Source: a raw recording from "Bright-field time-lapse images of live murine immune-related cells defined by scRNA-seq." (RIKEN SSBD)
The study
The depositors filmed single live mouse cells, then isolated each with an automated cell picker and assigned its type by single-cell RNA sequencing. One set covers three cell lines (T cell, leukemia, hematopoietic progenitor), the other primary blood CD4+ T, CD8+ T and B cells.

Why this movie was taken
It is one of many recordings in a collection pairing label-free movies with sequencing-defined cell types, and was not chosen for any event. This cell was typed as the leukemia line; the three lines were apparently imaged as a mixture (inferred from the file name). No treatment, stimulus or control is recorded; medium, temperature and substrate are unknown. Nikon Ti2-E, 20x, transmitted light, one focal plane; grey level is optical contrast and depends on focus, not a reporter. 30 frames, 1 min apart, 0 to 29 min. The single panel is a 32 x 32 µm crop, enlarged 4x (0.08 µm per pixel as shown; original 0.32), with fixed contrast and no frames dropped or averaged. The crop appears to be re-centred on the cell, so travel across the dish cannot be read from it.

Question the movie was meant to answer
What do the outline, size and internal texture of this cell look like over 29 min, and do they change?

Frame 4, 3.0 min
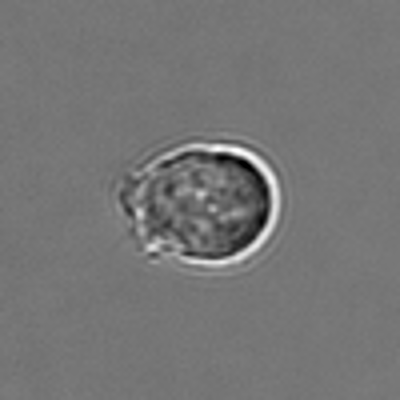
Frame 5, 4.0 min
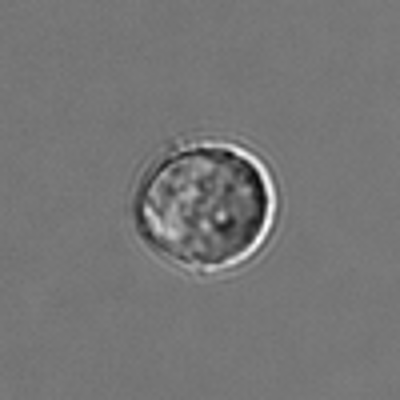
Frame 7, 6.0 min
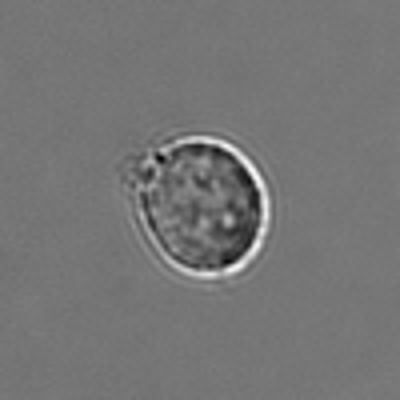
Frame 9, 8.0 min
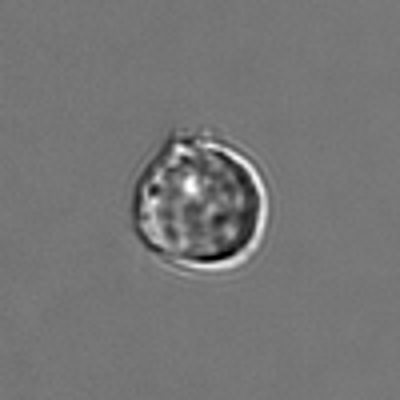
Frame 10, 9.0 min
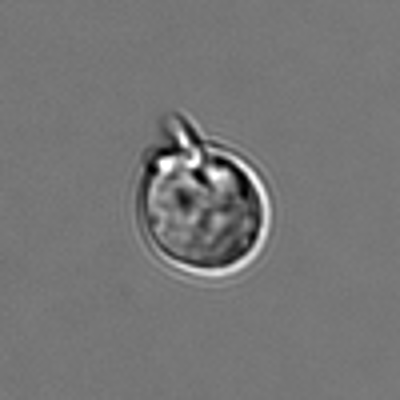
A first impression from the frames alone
Ruffles may start repeatedly near one border of the active zone and drift around the edge in one sense, then restart. The notes treat the shifting protrusion site as irregular. Placed by eye around the perimeter, with the fold at 1 min as 0°, the sites look ordered. Run 1: about 0° (1 min), 45° (2), 40-90° (3), then a bulge near 130° at 5 min while a new knob stands near 0°. Run 2: about -15° (13), 55° (14), 110° (16), with a new fold at the starting border by 16-17 min. Run 3: about 0° (22), 20° (23), 25-90° (24), 55-110° (25), then a restart near -15° (26) and about 10-40° (27-28). Slower drifts at 5-7, 9-11 and 19-21 min go the same way. Structures stand near the starting border at 1, 5, 9, 13, 17, 22 and 26 min, and low or compact caps at 4, 8 and 12 min, hinting at a recurrence of about 4 min. Laterally travelling actin waves are known in other motile cells; a repeated handed sweep from a fixed start site would be notable here. Weaknesses: identity between frames is assumed, structures also stand near the start at 7, 8 and 11 min, jumps such as 21 to 22 min are read as restarts, and the pattern was found after the fact at one-minute sampling.

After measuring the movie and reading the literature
Ruffles mostly one-sided; handed sweep not established
One leukemia cell keeps throwing short-lived membrane folds mostly from one side of its edge; a few short runs seem to move counter-clockwise, but their order is not reliably different from shuffled frames, and three sister cells show no shared direction.

The tests that the claim most needs could not be run: film fast enough to follow one fold, and a check for whole-cell rotation. Internal texture is lost within a minute, so rotation cannot be read. Of the tests that could be run, most came out against it.

This one leukemia-line cell stays round for 29 minutes while one side of its edge puts out and withdraws folds, spikes and veils. The first reader suggested that these start near one border of the active side, drift round in one sense and restart about every four minutes.

The folds are real and mostly one-sided: 28 of 31 peaks lie between 108 and 232 degrees, with three exceptions and a bulge near 270 at 5 min. The reader's ascending triplets can be found, such as 133, 173, 189 degrees at 1-3 min.

The rule is not established. Folds also move back, for instance 159 to 133 at 21-22 min and 219 to 193 at 24-25 min, and steps one way and the other number 9/7, 8/7, 7/7 and 10/6 in four readouts. Shuffled frames give P 0.17 to 0.89 for direction, sawtooth shape and lateral correlation. In its favour, a score for long runs gives P 0.003 at one setting. Corrected for settings, the four readouts give 0.041, 0.079, 0.23 and 0.63, the last with opposite sign. No four-minute rhythm stands out. A tidy simulated sweep would be found 74-85% of the time, a loose one only about 30%, so a loose or intermittent drift remains possible.

All three sister cells opened ruffle, none with this sense significantly; two lean clockwise, one at P 0.055. The one progenitor and one T-line cell opened barely ruffle.

Could the processing have made it? Re-centring and circle fitting add roughly 10 degrees of error, too little for the large jumps but enough to flip small steps. No frames were averaged or dropped according to the record. One-minute sampling is the greater danger: it can turn unrelated folds into apparent travel.

The simplest account, about 78% likely, is a polarised cell with one ruffling front and new folds at variable places. Actin, polarity and fold identity are inferred. Dictyostelium pseudopods grow for about 13 s, and its unattached shape waves, the nearest known result opened, run at 35 um/min along alternating sides. The record says nothing on edge dynamics, and no source paper was found. Nothing new is established; filming every 2-5 s would decide.

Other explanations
1. Intermittent lateral waves without a fixed sense or start: about 0.13. For: ascending triplets; broad multi-peaked ruffles at 3, 7, 10, 25 min; lateral shape waves elsewhere (PMC3305346). Against: no lateral-correlation excess at lag 1. Not excluded: at 35 um/min a wave would cross this roughly 11 um front in about 20 s and be aliased (inference).
2. Repeated one-way sweep from a fixed start: about 0.05. For: P 0.041 in one readout of four; P 0.003 at one selected setting. Against: reversals, opposite sign in one readout, no 4-min rhythm, 0 of 3 sister cells.
3. Whole-cell rotation: about 0.03. Texture is lost within a minute, so not tested; an active sector lasting 29 min argues against steady turning.
4. Crop re-centring or fitting: about 0.01 for the whole pattern. Fitted centres vary by about 10 px on a 61 px radius, so roughly 10 deg of angular error; this can flip small steps but not make 40-90 deg jumps. Two readouts did not use that fit.

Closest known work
Nearest: PMC3305346 (passages opened). Dictyostelium shape waves travel front to back along roughly alternating sides, about 35 um/min without surface contact. Same: protrusive activity moving along a cell edge. Differs: alternating sides rather than one sense, images seconds apart, another species.
PMC2668753 (passages opened): successive split pseudopods about 55-60 deg apart, alternating right/left about 3:1, interval about 15 s. Same: ordered sites. Differs: alternating and much faster than this sampling.
PMC5762918 (passages opened): stimulated immune cells with travelling ventral cortical waves near 1 um/s. Differs: proteins in the ventral cortex.
PMC7380942 (opened, one passage; abstract): Rho GTPase oscillations at the front; mechanism only.
PMC7465517 (not opened; abstract): ordered pseudopods and memory.
Neutrophil lateral waves are cited in PMC3305346; the original was not found. Left as new: nothing established.

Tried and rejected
Four angle readouts: edge energy with passive-rim fit, fixed-centre outer radius, tallest peak, protruding area on the 100 px grid. Tests: step signs, skew, lag-1 correlation asymmetry, run coverage with family correction, autocorrelation, spectrum. They share data and are not independent. The reader's hand-placed list gives one-sided P 0.043, 0.12 and 0.011, but it was chosen after the fact and omits frames. First sister-movie kymographs missed most ruffles and a check returned nothing; a check replaced them. An earlier statement of mine that all folds lie at 108-236 deg was too strong and is corrected. "Not real" here means that the ordering is not established, not that the folds are absent.

